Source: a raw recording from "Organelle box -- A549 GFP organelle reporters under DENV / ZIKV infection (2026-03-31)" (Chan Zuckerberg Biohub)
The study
Live human lung adenocarcinoma cells (A549), each well carrying one GFP-tagged organelle marker, were imaged in 3D every 6 h on a spinning-disk confocal in two uninfected wells, a Dengue-virus well and a Zika-virus well.

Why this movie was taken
It is one field of many in a systematic collection pairing organelle reporters with label-free images during infection; nobody chose it for what it shows, and it may be uneventful. This is the Dengue well, C2 (9 fields with this marker). Left panel: GFP-TOMM20, marking the mitochondrial outer membrane, as a maximum projection that may not span the cells' whole depth, shown reduced in size with gamma 0.7 and fixed contrast; the brightest parts can saturate. Right panel: label-free phase of the same field, one plane. Scale 0.352 µm per pixel. Only 4 frames, at 0, 6, 12 and 18 h after the first; filming began a few hours after virus was added (exact time and dose not given). No channel reports which cells are infected. Cells can move, divide or detach unseen between frames. Bleaching, drift and focus are uncorrected.

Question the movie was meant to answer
Do the mitochondria, and the cells' number, shape and attachment, change over 18 h in a Dengue-exposed well, and if so how?

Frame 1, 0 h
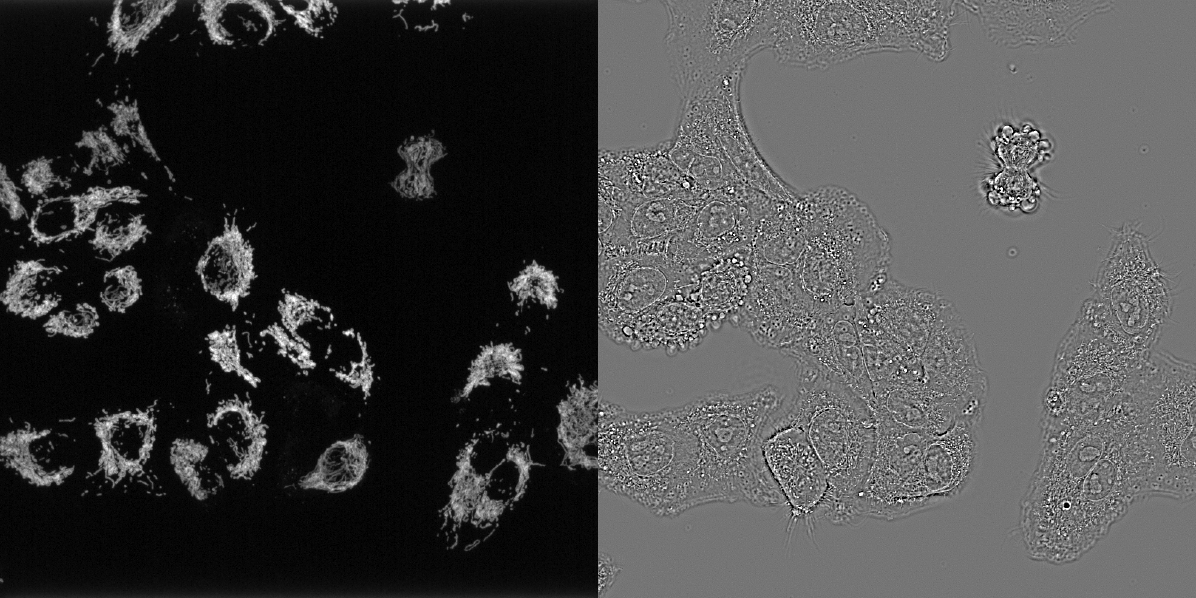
These are A549 lung epithelial cells, which spread flat and adhere to one another in islands. Their mitochondria lie along microtubules, and fusion and fission balance to set how long each tubule is. TOMM20, a receptor of the outer-membrane protein import complex, outlines them. Dengue copies its RNA on remodelled ER, which contacts mitochondria. Other work reports both mitochondrial elongation, through reduced DRP1 activity (reviewed in PMC12469820), and mitofusin cleavage by the viral protease in A549 cells, where 24 h of infection impaired fusion without significant cytotoxicity (PMC4696832). Either longer or more broken networks could therefore follow, with cell death usually later.

At this first time point most cells look healthy and attached, with thin lamellae at the island edges and clear nuclei with nucleoli. Their mitochondria are mainly short to medium tubules packed around the nucleus, with a few stray pieces toward the periphery. Networks already differ between cells, some dense and clumped, others filamentous, and a few flat, nucleated cells carry almost no GFP, so reporter expression is uneven. One isolated cell is in cytokinesis: it is pinched at the middle, blebbing at both poles and held by retraction fibres, with mitochondria in both halves. A compact cell at the lower island edge also trails retraction fibres, perhaps rounding up or respreading. Two adjoining cells at the edge of the left-hand island are coarsely granular and blebby, each with a small, compact network; they could be daughters respreading after division. None of this can be tied to infection, and virus was already present, so this is an early state rather than an uninfected baseline.

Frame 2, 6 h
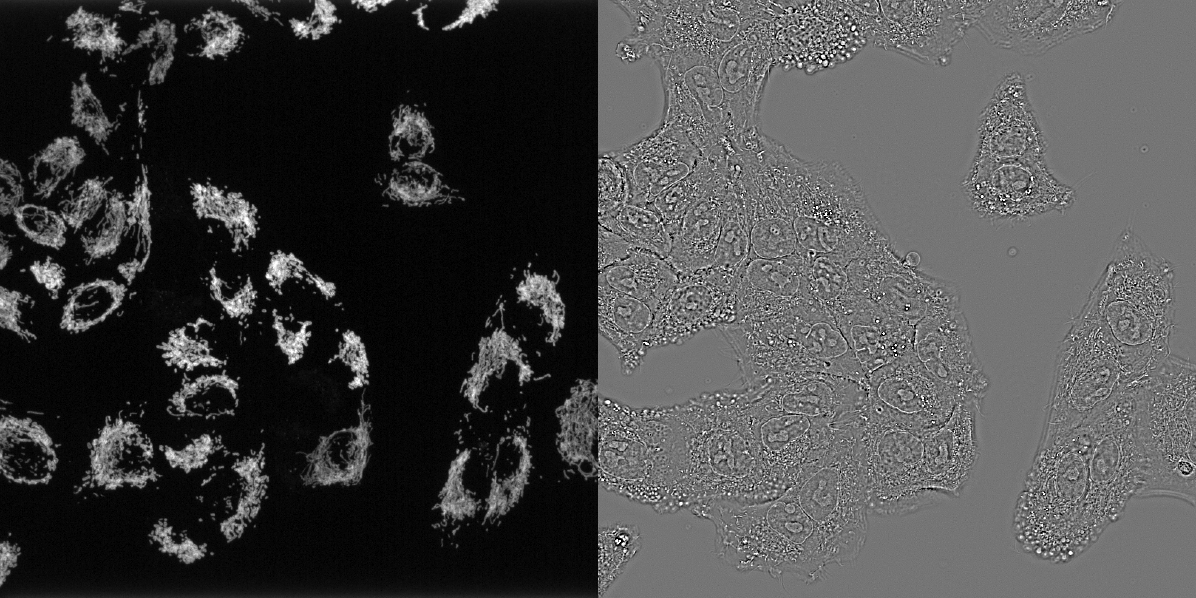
The cells are still growing and moving, with no sign yet of virus-driven damage. The isolated cell in cytokinesis has completed division: its blebs and retraction fibres are gone, and two flattened daughters lie side by side, each with mitochondria gathered around its own nucleus. Re-formed adhesions and an interphase microtubule array probably drive this respreading. The large island has reshaped too, pushing broad lamellae outward at its lower edge. The compact cell there is no longer recognisable, and flat cells with clear interphase nuclei and crescents of mitochondria now occupy that edge, which fits respreading, perhaps after division, better than detachment.

Mitochondria remain mostly perinuclear tubules. Some networks are chunkier and others finer, and one narrow cell in the left island has long tubules in parallel, probably aligned along microtubules as it stretched. This mixture shows no field-wide shift toward elongation or fragmentation. Of the two granular neighbours in the left island, only one granular cell is still obvious, so the other has probably flattened. A cell in the top island is now strongly vesiculated. Equally granular, blebby cells occur at island edges in uninfected wells, so neither change points to Dengue.

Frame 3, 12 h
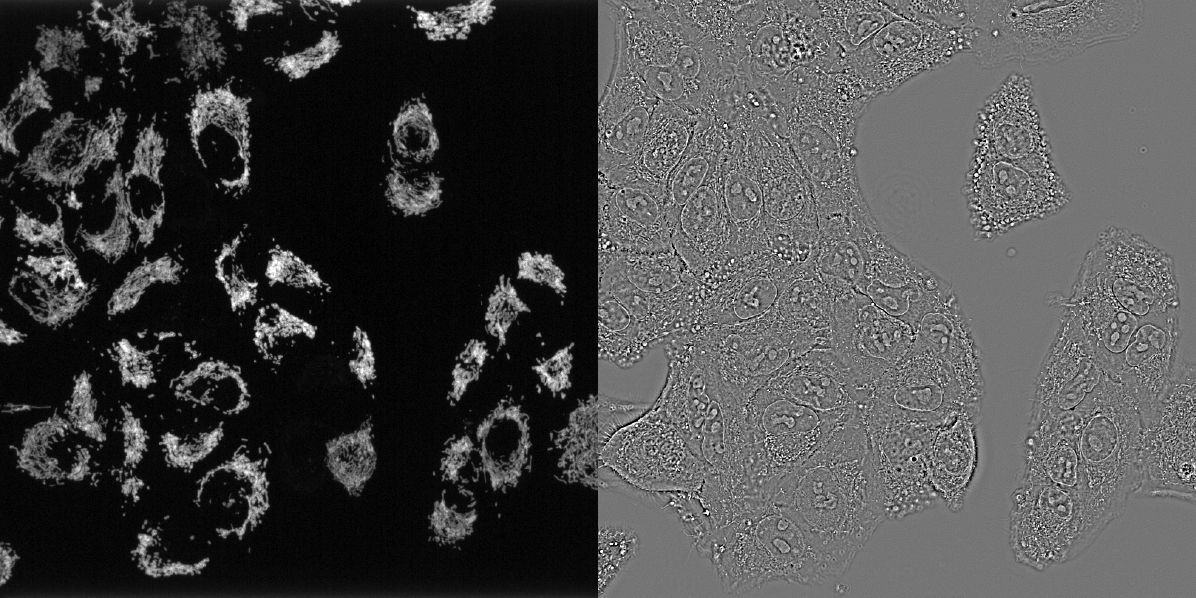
The cells are still multiplying and closing gaps, so 12 h of filming has brought no obvious loss of growth or attachment. The right-hand island has gone from four nuclei, each with its own mitochondrial cluster, to seven smaller, closely packed ones. Most likely three of the four cells divided between frames, each daughter inheriting part of the network. Entry from outside is less likely, because the adjoining cell, recognisable by its dimmer and finer filaments, is still in place. In the left half, the lobes that were joined by narrow bridges have spread into a nearly continuous sheet, probably through lamellar crawling and new cell–cell contacts as well as proliferation. At the notch that remains, one cell has drawn in a sharp, concave edge with retraction fibres, which suggests contraction or migration. The isolated daughters remain together.

Mitochondria stay perinuclear, as short to medium tubules mixed with finer filaments, so neither elongation nor fragmentation dominates. The narrow cell's long parallel array is no longer recognisable, probably because the cell changed shape. At the sheet's lower right edge, one cell has drawn in its mitochondrial tail and become more compact, as in migration, mitotic entry or early stress; one frame cannot separate these. In the top island, coarse vesicles now sit over a cell with a much dimmer network than the vesiculated cell had 6 h earlier. It may be a different cell, so whether the first one recovered cannot be said.

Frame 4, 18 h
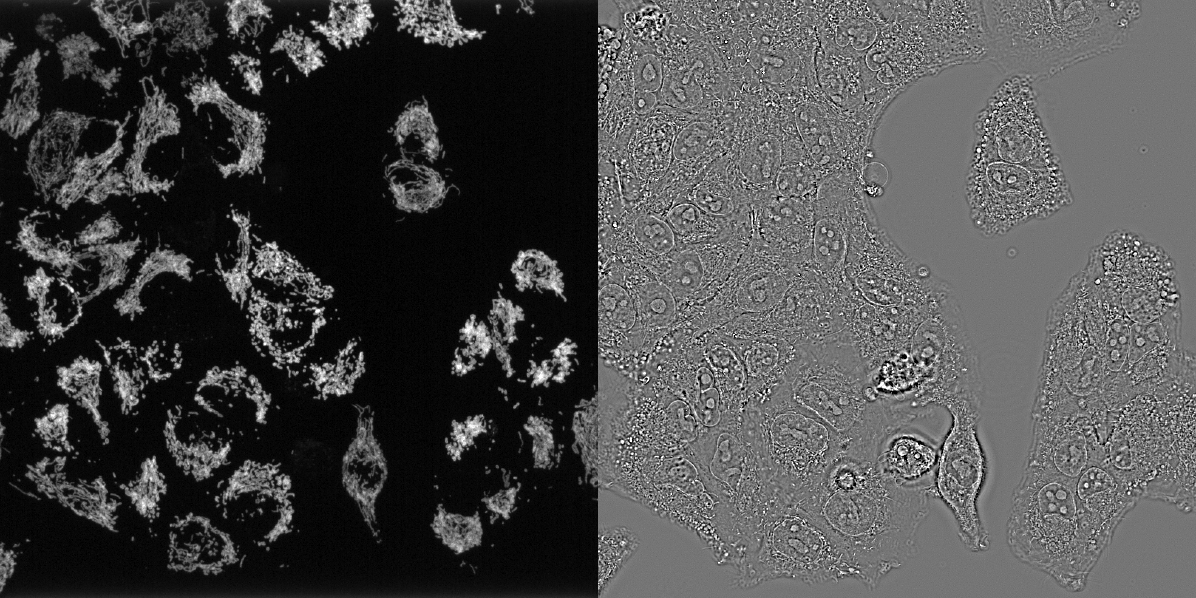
The culture keeps growing while a few cells round up or appear to die. The left-hand sheet fills its lower notch, and the right-hand island has gone from seven nuclei to eight: its one remaining large cell has been replaced by two smaller mitochondrial clusters, most likely a further division. At the sheet's lower right edge, however, one cell has shrunk into a dark, granular body and another has rounded up. The first looks like a dying cell; the second could be dying or entering mitosis. Two flat, nucleated cells with almost no reporter lay here in the earlier frames and are no longer recognisable as flat cells, so the bodies are probably those cells. Their low expression would explain why no clear TOMM20 network is seen, and their mitochondria cannot be judged. The compact cell beside them has become a spindle with long filaments running into its processes, which fits migration or partial detachment, perhaps as its neighbour withdrew, better than mitotic entry.

Several sheet cells now hold short, sometimes ring-like mitochondria, clearest in two neighbours beside the dark body whose dense clusters have opened out around their nuclei. Fission may be outpacing fusion there, through viral mitofusin cleavage, crowding or light stress, or the cells may simply have flattened so that pieces already short became resolvable. Other cells keep long filaments, and cells with open, short or ring-like mitochondria also occur in uninfected wells, so Dengue cannot be assigned as the cause.

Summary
A549 cells grow as adherent islands, with mitochondria arranged along microtubules and remodelled by fusion and fission. TOMM20 outlines the outer membrane, so it reports their shape but not their function. At 0 h, most cells were spread, with perinuclear, short to medium tubules, and one isolated cell was in cytokinesis. By 6 h its daughters had flattened, each with its own mitochondrial cluster, and the islands had pushed out lamellae. The right-hand island went from four nuclei at 0 and 6 h to seven at 12 h and eight at 18 h, as expected if each cell divided once. The bridged lobes on the left filled into a nearly continuous sheet. By 18 h two compact bodies lay at the sheet's lower right edge, one shrunken and probably dying, where two flat cells with almost no reporter had been; another dark, blebby body lay near the top. A neighbouring cell had become a spindle. Several sheet cells now held short, sometimes ring-like mitochondria, while others kept long filaments.

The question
The movie answers this partly. Cell number rose and the cells spread throughout: they covered about 49% of the field at 0 h and 71% at 18 h, and the TOMM20-positive area grew about 1.65-fold, against about 1.4- to 1.6-fold in four uninfected fields. Growth was therefore not visibly impaired. At 18 h a few cells were compact or detaching, though rounding for mitosis is not excluded for all of them. Mitochondria stayed mixed and mainly perinuclear. Isolated pieces had a median length of about 2.3–2.5 µm in every frame, within the 2.1–2.6 µm of the uninfected fields, so there was no detectable field-wide elongation or fragmentation; tightly packed networks cannot be measured this way. The opened-out, short mitochondria in a few cells at 18 h suggest local fragmentation or flattening, and similar cells occur without virus. Another field of the same Dengue well accumulated more dark, granular cells than this one, so one field does not stand for the well. Six-hour gaps prevent most cells from being followed securely. Without an infection marker, the movie cannot show that Dengue caused any change, or that infection had no effect.

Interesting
First, the dimmer GFP-TOMM20 cells, including the dividing cell and the later spindle, tend to have finer filaments, whereas brighter cells often look clumped. Brighter clusters also had wider profiles in all four uninfected fields (rank correlation about 0.25 to 0.6), so the trend does not need infection. Reporter dose may affect mitochondrial shape. Confidence is low to moderate, because brightness also blurs detail, and some dim cells have short mitochondria. Check with a dye in untagged cells.

Second, two adjacent sheet cells share opened-out, short mitochondria at 18 h. Their two clusters can be followed side by side from 0 h, with the main change between 12 and 18 h, next to the dying cell. They could be older sisters, neighbours infected together, cells under the same local stress, or cells flattening into space their neighbour left. The shared appearance is fairly clear, the cause is not. Faster imaging with lineage tracking, then Dengue envelope or double-stranded RNA staining, would separate these.

Third, coarse granularity and blebbing in two left-hand cells at 0 h is reduced by 6 h. It could reflect respreading after division, reversible blebbing, vacuoles or lipid-droplet turnover, and similar cells occur in uninfected wells. Confidence is low, since identity across gaps is uncertain. Image every few minutes with lipid-droplet and membrane dyes, in infected and uninfected wells.

